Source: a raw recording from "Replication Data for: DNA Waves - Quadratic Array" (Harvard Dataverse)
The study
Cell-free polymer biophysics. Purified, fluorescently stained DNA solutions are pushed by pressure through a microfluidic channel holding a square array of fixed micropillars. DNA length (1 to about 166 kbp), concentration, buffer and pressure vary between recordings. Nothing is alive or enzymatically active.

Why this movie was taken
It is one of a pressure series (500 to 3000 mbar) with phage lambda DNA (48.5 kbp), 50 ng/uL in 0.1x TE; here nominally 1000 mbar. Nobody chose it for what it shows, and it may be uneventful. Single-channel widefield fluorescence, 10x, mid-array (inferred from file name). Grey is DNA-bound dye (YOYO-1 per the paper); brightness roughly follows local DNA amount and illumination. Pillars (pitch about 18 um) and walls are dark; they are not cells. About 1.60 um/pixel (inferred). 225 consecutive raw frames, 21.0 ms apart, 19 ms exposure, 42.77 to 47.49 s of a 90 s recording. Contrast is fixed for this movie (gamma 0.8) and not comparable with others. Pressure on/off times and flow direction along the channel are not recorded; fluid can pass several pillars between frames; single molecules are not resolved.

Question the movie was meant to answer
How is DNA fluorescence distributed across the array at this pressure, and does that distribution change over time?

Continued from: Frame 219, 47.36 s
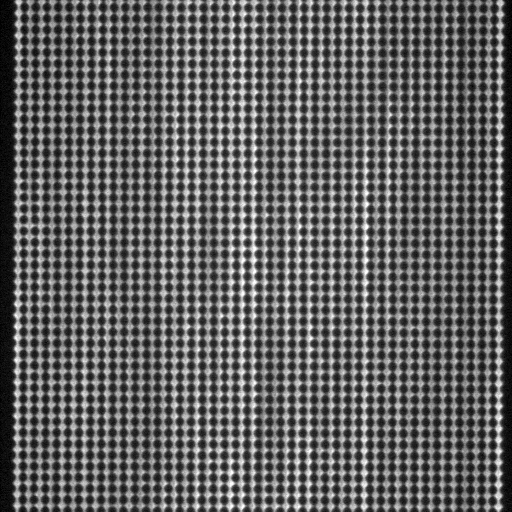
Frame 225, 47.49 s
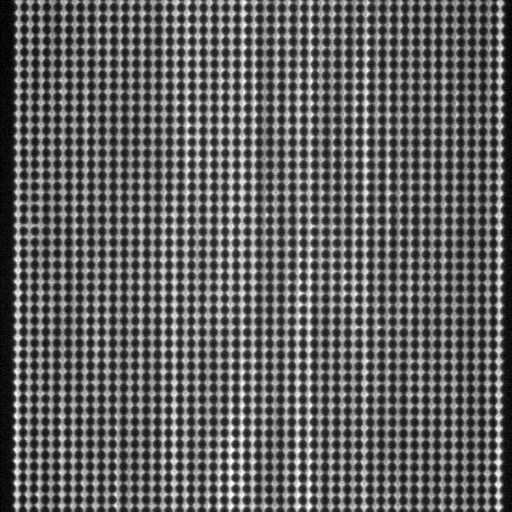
The DNA solution is still carrying polymer-rich stretches along the same direction as before. The second midline track's rich stretch advances from the middle of the view at 47.41 s toward that end by 47.43 s. A broad stretch of the first track, two to three gaps wide, seems to follow by roughly eight pillars from 47.45 to 47.47 s. Both fit the earlier 6 to 7 mm/s estimate, though blurred edges make the steps approximate.

By 47.49 s, new rich stretches occupy both midline tracks at the trailing end, with the outer track and the far-side strand also enriched. These four streams lie about five to six pillars apart, but each steps sideways by about a gap, so the spacing remains loose.

Over these 4.7 s, DNA stays streaked and centrally enriched, fluctuating within tens of milliseconds without a net trend. Elastic stress is probably involved, but an uneven upstream supply remains possible. The bridged patch near the side wall persists.

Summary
Pressure drives purified lambda DNA, probably near coil overlap, through fixed pillars. In other work, such flow stretches coils faster than they relax, and stored elastic stress destabilises it. Here DNA fills every gap but concentrates in lanes parallel to the walls, already present at 42.77 s: two near the midline, an outer track, and an intermittent strand on the far side. The pattern is carried along the array in one direction throughout, about 8 to 9 pillars (0.15 mm) per 21 ms, or 7 to 7.5 mm/s, so contents are replaced about every 0.11 s. In companion recordings the shift is about 4, 11 and 15 pillars per frame at 500, 1500 and 2000 mbar, so it rises with pressure as transport by the fluid should. Clear packets pass at 44.90–44.98, 46.23–46.31 and 47.07–47.13 s. Streams widen, narrow and step sideways, but the confinement to one gap near 45.07 s did not last. Tracks outlasted the fluid in them, with no visible net gain or loss. Elastic stress is a probable cause, not a demonstrated one.

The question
This movie answers the question partly. DNA is distributed unevenly, in lane-like streams along the channel, favouring the central region (42.77, 44.12, 45.07, 46.58 and 47.49 s). On average the first midline gap is about 28% brighter than the mean gap, and the second and outer tracks about 15 to 17%. The distribution changes continually, as at 43.53–43.74 s, when the outer track was for a time the richest, and 47.22–47.36 s, yet the same approximate tracks return and no trend emerges over 4.7 s. Most change at one place is transport. Fluctuations are as strong where fluid enters the view as where it leaves, so the streams were probably formed upstream. The 19 ms exposure smears packets over about eight pillars, and streaks lengthen with speed across the pressure series, so much of their length is blur. Illumination could add to the central bias, brightness is uncalibrated, and there is no no-flow reference, so the movie cannot show that this pressure causes the pattern.

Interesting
First, the tracks persist, loosely five to six pillars apart, while their DNA is replaced. In other work with more concentrated DNA, waves in square arrays travel without local bias and leave no pattern in a long average (PMC10893274). Here even the average keeps tracks, and the midline ones recur at nearly the same gaps at 1500 and 2000 mbar, while the fluctuations show no preferred sideways spacing. This favours an upstream or device cause over a self-selected spacing. Confidence moderate. Test: image from the inlet, use a second device, change pillar pitch, and compare dilute or short DNA.

Second, sideways displacement of the streams travels with the DNA at the same speed, clearly at 47.32–47.36 s and on average throughout. Bends probably form upstream and are carried in. Confidence moderate. Test: shorter exposures, tracer beads and two simultaneous viewing positions.

Third, signal bridges cross-gaps at a fixed site near one side wall in every frame, and at the same pillars in the 1500 and 2000 mbar recordings. It is therefore a lasting feature of the device or of material held there, not something that forms during this movie. I am confident that it recurs, not of its cause. Test: rinse with dye-free buffer, then nuclease, and inspect the pillars by brightfield.

